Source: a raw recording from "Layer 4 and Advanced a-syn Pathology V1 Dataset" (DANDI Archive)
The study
Alpha-synuclein preformed fibrils, which seed Lewy-like aggregates, were injected into mouse primary visual cortex (V1), and neuronal calcium was later imaged there in vivo. One part covers layer 4 at 3-6 months; this recording belongs to the advanced-stage part (11-13 months).

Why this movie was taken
It is one of many runs collected to follow V1 activity. Live Thy1-jRGECO1a mouse 1161, 12 months after injection; the file does not say whether it received fibrils or was a control. The run is labelled DG (read as drifting gratings); stimulus times are not stored. Two-photon imaging of jRGECO1a, a red calcium indicator in excitatory neurons that brightens when they fire; it does not label aggregates. Left: fluorescence, fixed contrast. Right: same field, dF/F above each pixel's 30th percentile, black 0% to white +43%; fine speckle is noise and embossed edges are tissue motion. 150 frames, 0-59.6 s, about 0.4 s apart (10 Hz, 4 raw frames averaged; raw frames 856-1455 of 1500). Rigidly aligned and smoothed in time and space, so brief or faint events are blunted. Scale not recorded; the picture may be rotated or mirrored. The excerpt was not chosen for its content and may be uneventful.

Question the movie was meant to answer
What calcium activity, if any, occurs in this V1 field during a visual stimulation run, and where and when?

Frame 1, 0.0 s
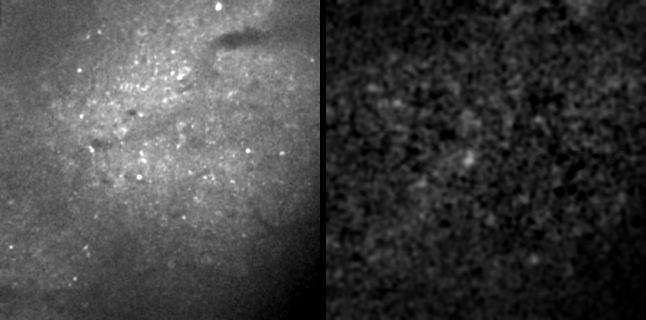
The excitatory neurons of this patch of mouse V1 carry jRGECO1a, which brightens when spikes open voltage-gated calcium channels and calcium binds the sensor. Their cell bodies sit in a neuropil of dendrites and axons that also carries indicator, so the baseline is a diffuse glow, and the dark elongated gap near one edge is probably a blood vessel, since blood lacks the sensor. In the V1 of other Thy1-jRGECO1a mice, drifting gratings drive tuned subsets of neurons, and after the last response peak their signal halves within about 0.11-0.18 s [PMC6181368], so signal lasting much longer here implies continued firing. Shared neuropil changes linked to arousal often lie underneath. The compact bright puncta are probably not active cells: they hardly stand out in dF/F, and jRGECO1a accumulates in lysosomes in these lines [PMC6181368], while lipofuscin autofluoresces in old cortex. They cannot be read as alpha-synuclein aggregates.

The run asks which neurons fire, and when, in this animal of unknown treatment 12 months after injection. At this moment few cells stand out, but the network is not at its floor: neuropil is already about 5% above baseline across most of the field. One small site near the centre has raised calcium, probably a soma or a cluster of processes that has just fired, and a few fainter spots nearby barely exceed noise. Smoothing may hide single spikes.

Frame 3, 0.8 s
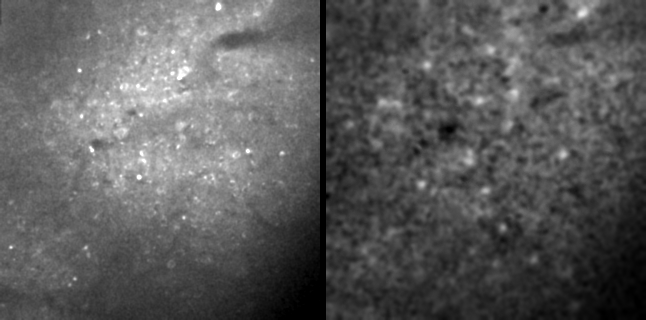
The network's shared activity is building: calcium is now rising across much of the field at once, in the neuropil as well as in single cells. The diffuse dF/F, about 5% at the start, reaches about 8% at 0.4 s and 12% by 0.8 s, so many dendrites and axons are probably being driven together, by a grating, an arousal or movement change, or a spontaneous network event. Without stimulus times these cannot be separated.

On this shared rise, several compact sites brighten. One on the far side of the vessel leads at 0.4 s, and one right of centre follows, matching a rounded, soma-sized body that becomes clearer in fluorescence. The site near the centre that was active at the start stays raised, suggesting continued firing.

The vessel brightens about nine-tenths as much as the tissue beside it, probably because out-of-focus neuropil glows over it, so it is a poor reference. The unlit corner barely changes and the brightest puncta rise far less than the neuropil. That argues against stray light or a general change in brightness and favours indicator signal.

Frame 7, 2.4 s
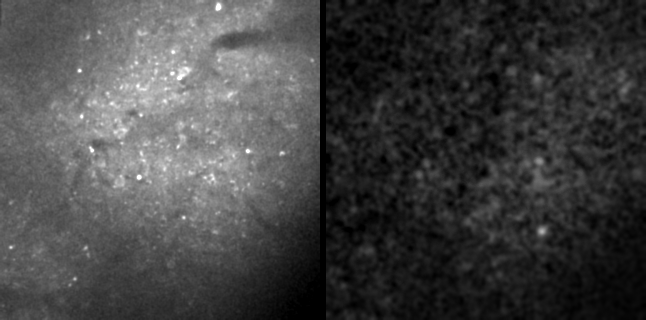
The shared rise has ended: it peaks near 1.2 s, persists through 1.6 s, fades last in the neuropil right of and below centre, and falls almost field-wide by 2.4 s. Several compact sites above centre change out of step, one strongest near 1.2 s and its neighbour near 1.6 s, then fade. Staggered firing of individual neurons explains this well, with calcium pumped out and the sensor unbinding.

The rounded body right of centre dims back toward neuropil level over about a second, as expected of a soma that has stopped firing. A dark dF/F spot left of centre marks an angular, soma-like body that keeps nearly the same absolute brightness, within a few percent, while the neuropil around it rises by about 20%. It probably belongs to a cell that stays silent, or to a structure holding little responsive indicator. It loses contrast only because its surroundings brighten, so it is weak evidence for movement through the focal plane, although a small shift is possible.

One compact site below and right of centre is visible from 2.0 s and stands out at 2.4 s, possibly a newly firing cell.

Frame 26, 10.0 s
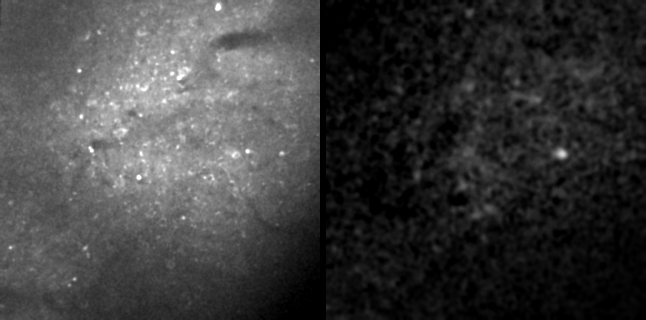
The network falls back, stirs weakly, goes quiet and switches on again. Shared calcium sinks to baseline by 4.0 s, returns faintly at 4.8 to 5.2 s, mostly above and right of centre, then sinks again until nearly every pixel is at or below baseline from 6.0 to 7.6 s, as expected when spiking is sparse and calcium is pumped out. The site seen at 2.4 s is gone by 3.6 s, so it was brief.

Between 7.6 and 8.8 s the neuropil brightens field-wide and several compact sites join. The strongest, right of centre, is the rounded soma from the first rise, about 70% above its resting fluorescence near 9.2 s and still raised at 10.0 s. A soma-like body left of centre also flares at 8.8 to 9.2 s, then largely fades. Both probably fired bursts.

The dark dF/F spot left of centre returns because the angular body there again stays flat while the neuropil rises, so tissue movement is not needed to explain it. A grating or an arousal change could drive each rise. With the weak one counted, they come roughly 4 s apart, which is worth watching but too few to call a rhythm.

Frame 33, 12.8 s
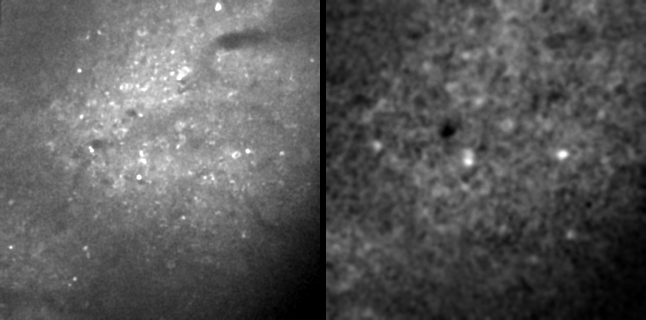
The network completes another quiet-to-active cycle. Field-wide fluorescence drops below baseline by 10.8 s, stays low through 11.6 s, then rises from 12.0 s and abruptly by 12.4 s. At 12.8 s the neuropil is still climbing and shared dendritic and axonal calcium probably contributes. Counting the weak rise at 5.2 s, successive rises begin roughly 4 s apart, so a repeating grating is a reasonable candidate, though a spontaneous or arousal rhythm could look the same.

A small vertical pair just left of centre leads at 12.4 s, and the soma-sized body right of centre follows at 12.8 s. Both were raised in the previous rise, and the pair was active at the start, so the same neurons are probably being recruited again. The angular body again keeps its absolute brightness within a few percent while its surroundings gain nearly 20%, which produces the dark dF/F spot and its apparent fading. That body therefore looks silent rather than out of focus.

The right-hand body lost most of its signal within about 0.8 s after 10.0 s. With an indicator whose signal halves in under 0.2 s in other V1 recordings [PMC6181368], this fits calcium clearance.

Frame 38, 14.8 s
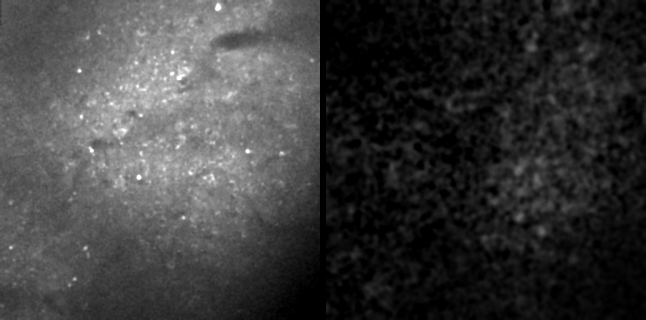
The shared episode peaks and then ends: neuropil brightness is highest at 13.2 to 13.6 s, falls from 14.0 s and is near baseline by 14.8 s. The decline is uneven. Neuropil left of centre darkens first, while that right of and below centre stays raised longest, as in the first episode. Dendrites and axons there may keep firing longer.

The soma-sized body right of centre and the lower member of the pair near the centre peak near 13.2 s, when a few sites above and below them join. Among these is the soma-like body further left that flared at 8.8 s, again about 40% above its resting fluorescence. Most fade by 14.0 to 14.4 s. The right-hand body loses more than half its contrast between 13.2 and 14.0 s, a speed well within that of this fast sensor once spiking stops.

The angular body regains its contrast by 14.8 s, but only because the neuropil around it dims; its own brightness hardly changes through the episode. The exchange therefore supports a silent body within active neuropil better than axial movement, although a small shift cannot be excluded.

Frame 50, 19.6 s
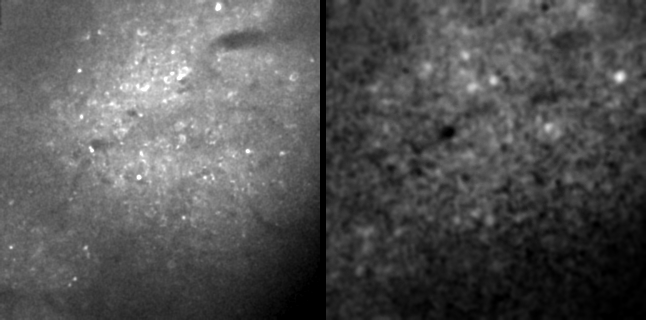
Shared calcium signal in the network drops to its low point, makes a weak start, then rises strongly. Almost every pixel is at or below baseline at 15.6 s. The neuropil recovers faintly through 17.2 s, rises modestly across the field at 17.6 to 18.0 s, sinks again by 18.8 s and is much brighter at 19.6 s. Common drive to dendrites and axons, by arousal or a grating, is the likeliest cause, since the brightest puncta hardly change.

At 19.6 s a cluster above centre, a site right of centre and a stronger one nearer the edge, just beyond the vessel, stand out. The last matches a rounded, ring-like body newly clear in fluorescence, as expected for a soma whose nucleus holds little indicator. It probably fired. The right-of-centre soma and the soma-like body left of centre, prominent at 13.2 s, take little part this time, so different neurons join different rises.

The dark dF/F spot left of centre accompanies both the weaker and the stronger rise. The angular body there stays within about 3% of its resting brightness throughout, so the spot marks a cell that does not join in and does not call for axial movement.

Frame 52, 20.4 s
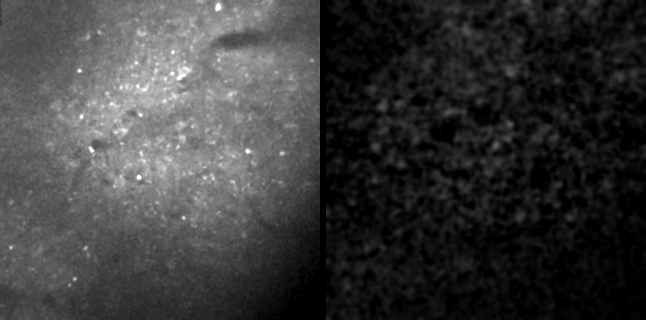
The shared episode ends quickly: neuropil calcium signal eases at 20.0 s, then drops across the field to near baseline by 20.4 s. The drive to these dendrites and axons was probably brief, and calcium was pumped out once spiking stopped.

The sites above centre and the ring-like body beyond the vessel dim by 20.0 s and are largely gone by 20.4 s. With a sensor whose signal halves in under 0.2 s in other V1 recordings [PMC6181368], a short burst would decay this way. The body loses its outline with the fall, as a soma does when its calcium returns to neuropil level.

The angular body left of centre becomes easier to see only as the surrounding neuropil dims; its own brightness is flat or slightly lower. Its dF/F spot is still dark and now has a thin bright rim above it, which may be a neighbouring process or slight sideways displacement.

One faint site near the centre, visible at 20.0 s, outlasts the shared fall. It may be a process or soma still firing, but it barely exceeds noise.

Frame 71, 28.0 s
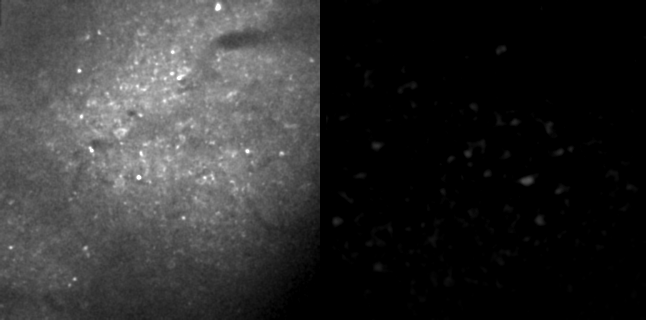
The network cycles once more and then enters a quiet spell. Neuropil calcium signal touches baseline at 20.8 s, is slightly raised at 21.6 s, when a few compact sites below and left of centre stand out, and eases by 22.4 s. It is moderately raised field-wide at 24.0 s and has fallen again by 25.6 s. By 26.8 s nearly all of the tissue is at or below baseline, as expected when shared drive to dendrites and axons lapses.

The clearest event is a single soma-like body on the far side of the vessel, opposite the ring-like body of 19.6 s. It is already rising at 22.8 to 23.2 s, ahead of the neuropil peak, is strongest at 23.6 to 24.0 s and still stands out at 25.2 s as the field fades. It lies where the first site lit up at 0.4 s, so the same neuron has probably fired again, this time for about two seconds. Its early start and long stay make it a good candidate for real firing.

At 28.0 s scattered sites rise without shared neuropil brightening. This suggests sparse local firing, although the strongest, right of and below centre, lies beside bright puncta, so slight sideways displacement could mimic it.

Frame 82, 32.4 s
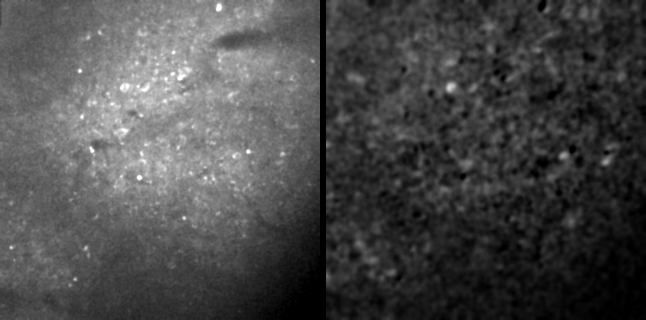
The network passes through a weaker shared rise, a lull and then an abrupt stronger one. Neuropil calcium signal climbs from 28.8 s, mainly above and left of centre, and peaks near 29.6 s. It falls first in the centre by 30.4 s and is low nearly everywhere by 30.8 s, so any shared drive was uneven.

As the field falls, the angular body left of centre stays raised through 30.4 and 30.8 s, then fades by 31.6 s. This body was flat through the earlier rises, appearing as the dark dF/F spot. It is now about 14% above its resting brightness, more than twice the neuropil's gain at 30.4 s, while nearby puncta hold their place. It is probably a neuron that has only now begun to fire, although slight focus drift cannot be excluded.

By 32.4 s the whole neuropil has brightened, and ring-like bodies above left of centre and right of centre emerge, probably active somata with indicator-poor nuclei. Puncta are embossed because the tissue has slipped slightly sideways, but the bright ones do not lose absolute brightness, so movement does not account for the shared rise.

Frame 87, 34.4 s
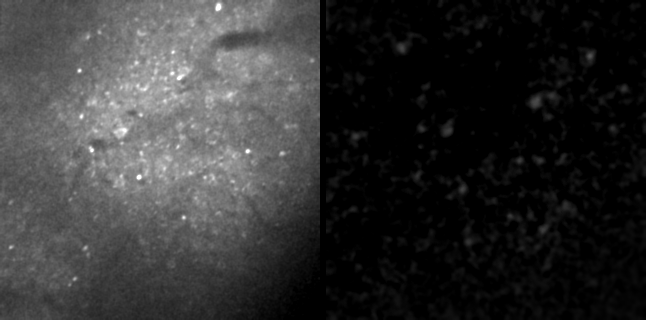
The shared rise crests and collapses: neuropil calcium signal is highest around 32.8 to 33.2 s, eases at 33.6 s and is at or below baseline nearly everywhere by 34.4 s. Within it, soma-like bodies brighten out of step. In a row above left of centre, the middle one is strongest at 32.4 to 32.8 s and its right-hand neighbour at 33.2 s. A site left of centre, with a short process-like extension, strengthens at 32.8 s and is the soma-like body that flared at 8.8 and 13.2 s. The ring-like body right of centre peaks near 33.2 s; it too joined both of those rises.

Staggered firing of neighbouring neurons explains this order, and repeated pairing of the two bodies suggests that they share an input. Most rings lose their outline by 34.4 s, as expected when somatic calcium returns to neuropil level while the puncta stay bright and in place.

The angular body left of centre peaks late, about 20% above rest at 33.6 s, and outlasts the field, just as at 30.4 to 30.8 s. That repeat strengthens the case for a neuron firing late in, or after, the shared rise.

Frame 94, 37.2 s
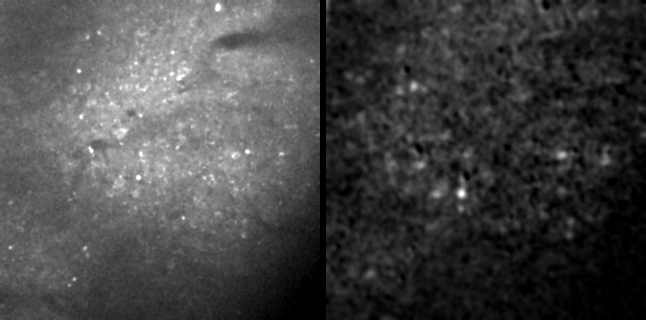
The network drops into its quiet state, then begins another shared rise led by a few local sites. By 35.2 s almost all the tissue is at or below baseline, including the angular body, so the drive to dendrites and axons has probably lapsed. Neuropil calcium signal returns faintly at 36.0 s, spreads at 36.4 s, more on the left, and is clearly raised field-wide by 37.2 s.

A site below the angular body and the ring-like body right of centre are both detectable at 36.4 s. A third, lower and nearer the centre, climbs steadily from 36.4 s to become the strongest by 37.2 s. These sites start before the neuropil is strongly raised and before displacement is obvious, and each stays in one place as it climbs, so they are reasonable candidates for neurons firing repeatedly at the head of a shared rise.

At 37.2 s, dark spots lie on the same side of several bright puncta, showing that the tissue has shifted slightly sideways. A shift this small embosses sharp puncta but would not by itself light up a whole soma.

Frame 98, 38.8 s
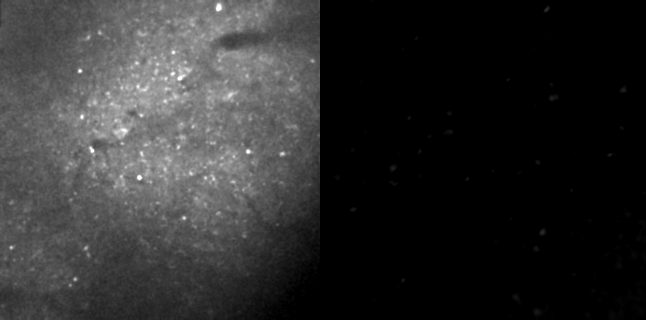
The network's shared episode peaks and collapses: neuropil calcium signal is highest at 37.6 s, eases at 38.0 s, drops sharply by 38.4 s and is at or below baseline almost everywhere by 38.8 s. Drive to dendrites and axons has probably ended, letting calcium be pumped out. A fall over about a second is not too fast for this sensor, whose signal halves in under 0.2 s in other V1 recordings [PMC6181368].

The lower site and the ring-like body right of centre stay bright through 37.6 s, dim at 38.0 s and are nearly gone by 38.4 s, with the ring losing its outline in fluorescence. That course fits somata that stop firing together with the field. The dark spots beside the puncta disappear too, so the tissue also slips back sideways, but the puncta keep their brightness and do not suggest a change of focal plane.

One site above left of centre fades while the neuropil is still rising, and an elongated one just above the angular body outlasts the main fall through 38.4 s. These are probably locally active cells or processes.

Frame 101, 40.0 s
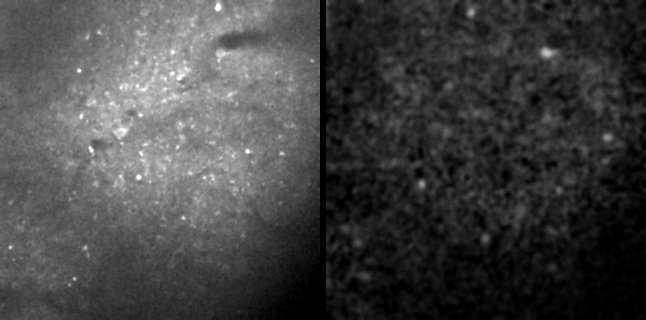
The network reaches its lowest point at 39.2 s, with almost no tissue above baseline, then begins another shared rise. Neuropil calcium signal returns faintly at 39.6 s, mainly on the left, and by 40.0 s is raised across most of the field. The vessel gains about three-quarters as much as its surroundings. Indicator in dendrites and axons probably contributes, driven by a grating or by arousal.

A compact site at the vessel's edge is already detectable at 39.6 s and is the strongest by 40.0 s, when a small bright body becomes clearer there in fluorescence. It is probably a neuron or process firing, and it is not the site across the vessel that led the first rise, which stays quiet. Movement of the vessel edge could still mimic it.

The angular body and most puncta stay visible, with only slight sideways displacement. The angular body gains about as much brightness as the neuropil around it, so no dark dF/F spot appears. The brightest puncta rise only a little, which favours real neuropil activity.

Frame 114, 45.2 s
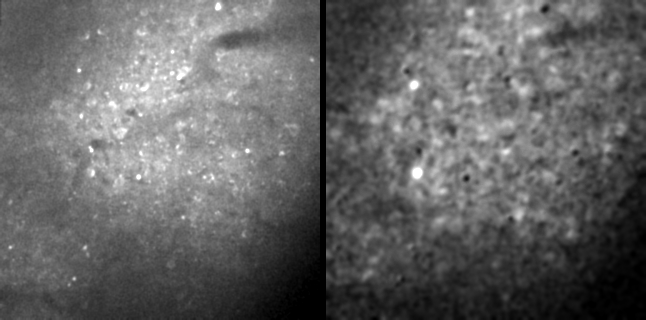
The network lets its modest rise lapse only partly, idles for about three seconds, then is recruited steeply. The rise peaks at 40.4 s. By 40.8 s it survives mainly above and right of centre, and from 41.2 to 43.2 s the neuropil sits near baseline but above the level of earlier lulls.

Several cells are active in this lull. A site toward the far edge climbs from 40.0 s, peaks at 41.2 to 41.6 s, fades by 42.8 s and is raised again at 43.6 to 44.0 s, so a neuron is probably firing in two bouts. The angular body rises to about 25% above its resting brightness at 41.6 to 42.0 s, three times the neuropil's gain and well above its level in quieter moments. Better focus in the resting plane therefore does not explain it, and firing is likelier. A site near a bright punctum is raised for over a second around 43.6 s.

By 45.2 s the whole neuropil is strongly raised. Two sites left of centre dominate, the lower matching the soma-like body that joined the rises near 8.8, 13.2 and 33 s, now far brighter. The dark spots at puncta mark structures that do not brighten with the neuropil, along with slight sideways displacement.

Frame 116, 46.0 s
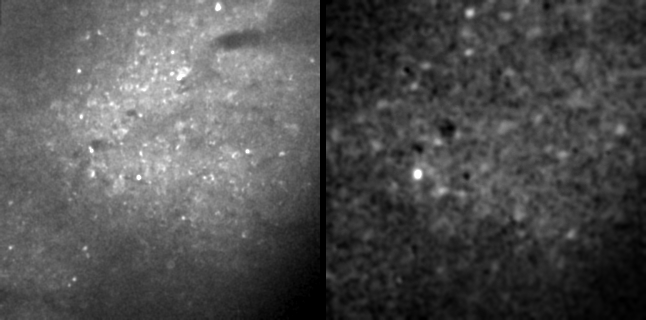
The network's shared drive crests and lapses here. Neuropil calcium signal is at its highest at 45.6 s, then falls across the field by 46.0 s, although not fully to the earlier quiet level. This probably reflects a real drop in dendritic and axonal calcium, because the brightest puncta, which should dim if the focal plane had changed much, hold their brightness.

The angular body follows a course of its own. It was still about 24% above rest at 45.2 s, falls to about 15% at 45.6 s while the surrounding neuropil is at its peak, and is nearly back at rest by 46.0 s. Its dF/F spot darkens and widens for that reason. A neuron that fired through the preceding lull and then fell silent would do this.

The two sites left of centre separate: the upper one dims by more than half by 46.0 s, while the lower, soma-like one is largest at 45.6 s, nearly double its resting fluorescence, and stays strong through the fall. Two neurons with different burst durations explain this. The sensor clears too fast for slow decay alone, so the lower one is probably still firing.

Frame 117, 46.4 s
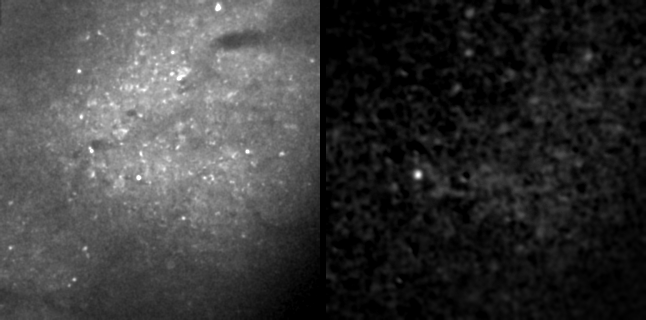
The network completes its return to quiet: by 46.4 s neuropil calcium signal is close to baseline over most of the field. A faint remnant is left in the centre and right of and below it, the region that also stayed raised longest after some earlier episodes. The angular body is back at its resting brightness. Its outline sharpens and its dark dF/F spot stops standing out because the neuropil around it has dimmed, so refocusing need not be invoked and the fall is mostly calcium clearance.

The lower soma-like site left of centre behaves differently. It shrinks and dims but remains by far the strongest signal, over 40% above its resting fluorescence and in the same place, while the field and most other sites fade. Signal lasting this long after the shared drive implies that the neuron keeps firing at a declining rate, because clearance alone would be much faster. A paired dark and bright edge at a nearby punctum shows that slight sideways displacement remains, but this cannot produce a signal of that size.

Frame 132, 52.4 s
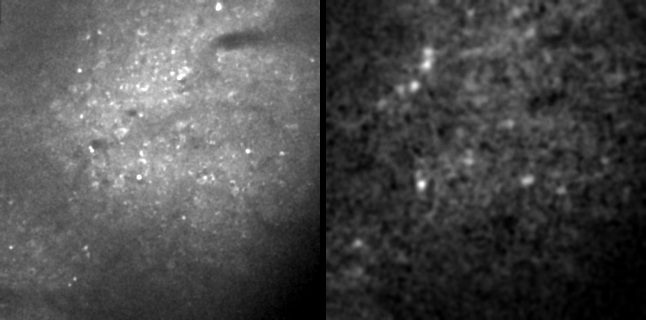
The network clears one shared episode, passes through a second and is entering a third. By 47.2 s almost all tissue is at or below baseline, with the soma-like site left of centre the clearest faint remnant. At 47.6 s that soma and the upper site left of centre brighten again while the neuropil is still near baseline, so the two cells lead the next rise together, as they dominated the last.

Neuropil calcium signal is raised field-wide from 48.0 to 50.0 s, with a shallow dip between, fades by 50.4 s, vanishes by 51.2 s and is up again at 52.4 s. The angular body gains about 20% through the long rise, slightly more than its surroundings, so it is active this time and leaves no dark spot.

Different sites dominate as each rise proceeds. At 48.4 s an elongated one near the centre takes over, in the place active at the start and near 8 and 13 s. At 51.6 to 52.0 s the upper left site leads again, and by 52.4 s an oblique chain runs from it, probably several neurons or one process. A strong site just below the earlier soma, while a nearby punctum holds its place, suggests a neighbouring cell rather than the same neuron.

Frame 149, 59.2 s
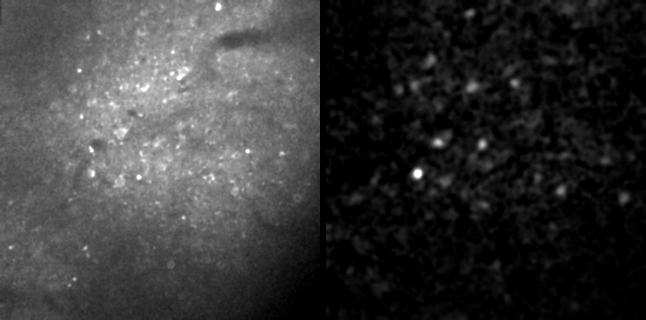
The network enters its longest active spell and then falls toward quiet, with a few cells still carrying raised calcium. Neuropil signal is high from 52.8 to 54.0 s, only dips at 54.4 to 54.8 s, peaks at 56.0 s, stays moderate through 58.0 s and is nearly gone by 59.2 s. The angular body gains only about 5% from 53.6 to 56.0 s while its surroundings gain about 20%, so its dark dF/F spot returns because the cell is nearly silent. A body at the vessel's edge, active earlier at 40 s, flares for about a second around 56.0 s, probably firing again.

The soma-like site left of centre, the one seen from 44.8 to 48.4 s, is the best candidate neuron in this run. It climbs from about 54.4 s, is bright at 56.0 s, eases at 56.8 to 57.2 s, then strengthens to 58.8 s even as the neuropil falls. Sustained firing fits this independence. A second site just below and to its right is strong from 54.0 to 57.6 s, then fades, so neighbours fire on different schedules. Several fainter sites also outlast the field, probably sparse local activity. Without stimulus times, none can be tied to gratings.

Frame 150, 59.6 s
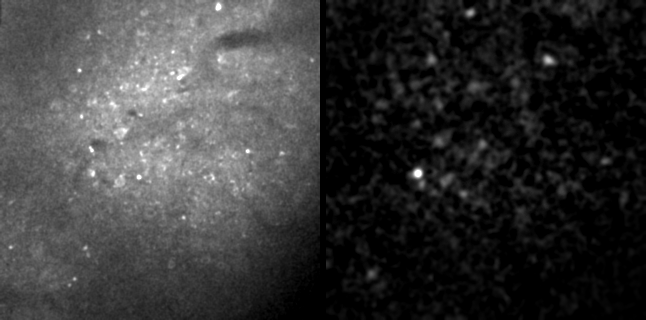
The network stays in its quiet state, with neuropil calcium signal near baseline, while a few cells act independently of one another. Most of the sites that outlasted the field at 59.2 s, including those near the angular body, the centre and toward the far right, dim together within 0.4 s, as expected if brief firing stopped and calcium was cleared. The soma-like neuron left of centre does not follow them. It stays at the top of the dF/F display, and in fluorescence its contrast slips by only about a tenth. With a sensor this fast, it is probably still firing rather than clearing calcium left from earlier spikes.

A site at the vessel's edge rises as the others fall, and its small body becomes clearer in fluorescence. It is the place that flared at 40 and 56.0 s. The puncta hold their places and the neuropil is quiet, so renewed local firing is plausible. One final frame cannot confirm it, and neither site can be tied to a grating.

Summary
Excitatory V1 neurons carry jRGECO1a in their somata, dendrites and axons. Spiking admits calcium and brightens the sensor; in other Thy1-jRGECO1a V1 recordings the signal halves in under 0.2 s after firing [PMC6181368]. This field alternated between quiet, with neuropil near or below baseline (for example 7, 15.6, 27, 35.5 and 39.2 s), and more than a dozen shared neuropil rises of about 10-26% over the quietest frames, peaking near 1, 5, 9, 13, 19.6, 24, 29.6, 33, 37.6, 40, 45.6, 48.4, 53 and 56 s. They tended to recur about every 4 s.

Different somata joined different rises. One left of centre flared near 9, 13, 33, 45-48 and 54-59.6 s, and one right of centre near 1, 9, 13, 24, 33 and 37 s. An angular body stayed flat through the early rises, making a dark dF/F spot, then became active after 29 s. Tissue slipped sideways slightly, embossing puncta. The brightest puncta rose only about 0.3 times as much as the field and did not dim, so axial movement is not needed to explain the rises, though small shifts remain possible.

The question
Partly answered. The movie shows recurrent shared neuropil signal plus sparse, cell-specific activity. The best evidence for a firing neuron is the soma left of centre at 45.2-47.6 and 58.0-59.6 s, when it stayed bright as the field fell. Other good cases are a soma across the vessel at 23-25 s, a site near the far edge at 40-44 s and the angular body at 41-44 s. The roughly 4 s recurrence also appears in another grating run of this animal and not in its spontaneous run, so gratings may pace it. Without stimulus times this stays unproven, and tuning cannot be assessed. Nor can an effect of alpha-synuclein, because this animal's treatment is unknown.

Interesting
1. Shared rises kept a steady phase at a 4.0 s period through the run. Repeated gratings could drive them, or a behavioural rhythm could. Of two other mice on grating runs, one showed it weakly and one not. Confidence is moderate for the rhythm and low for its cause. Stimulus times, with pupil and running records, would test this.

2. The soma left of centre joined only some rises, and its last bout lasted about five seconds. It could be stimulus-tuned, burst-firing or hyperactive; fibril-seeded mice show raised activity and synchrony in somatosensory cortex [PMC8643497], but this animal may be a control. Confidence is high for activity and low for cause. Aligning its bouts to grating direction would help.

3. The angular body was silent, then fired late in or after shared rises from 29 to 45 s, and was nearly silent again at 53-56 s. It could be a neuron released as shared drive wanes, or one changing state. Confidence is moderate, since slow focus drift could contribute. A z-stack and a static red reference would separate these.

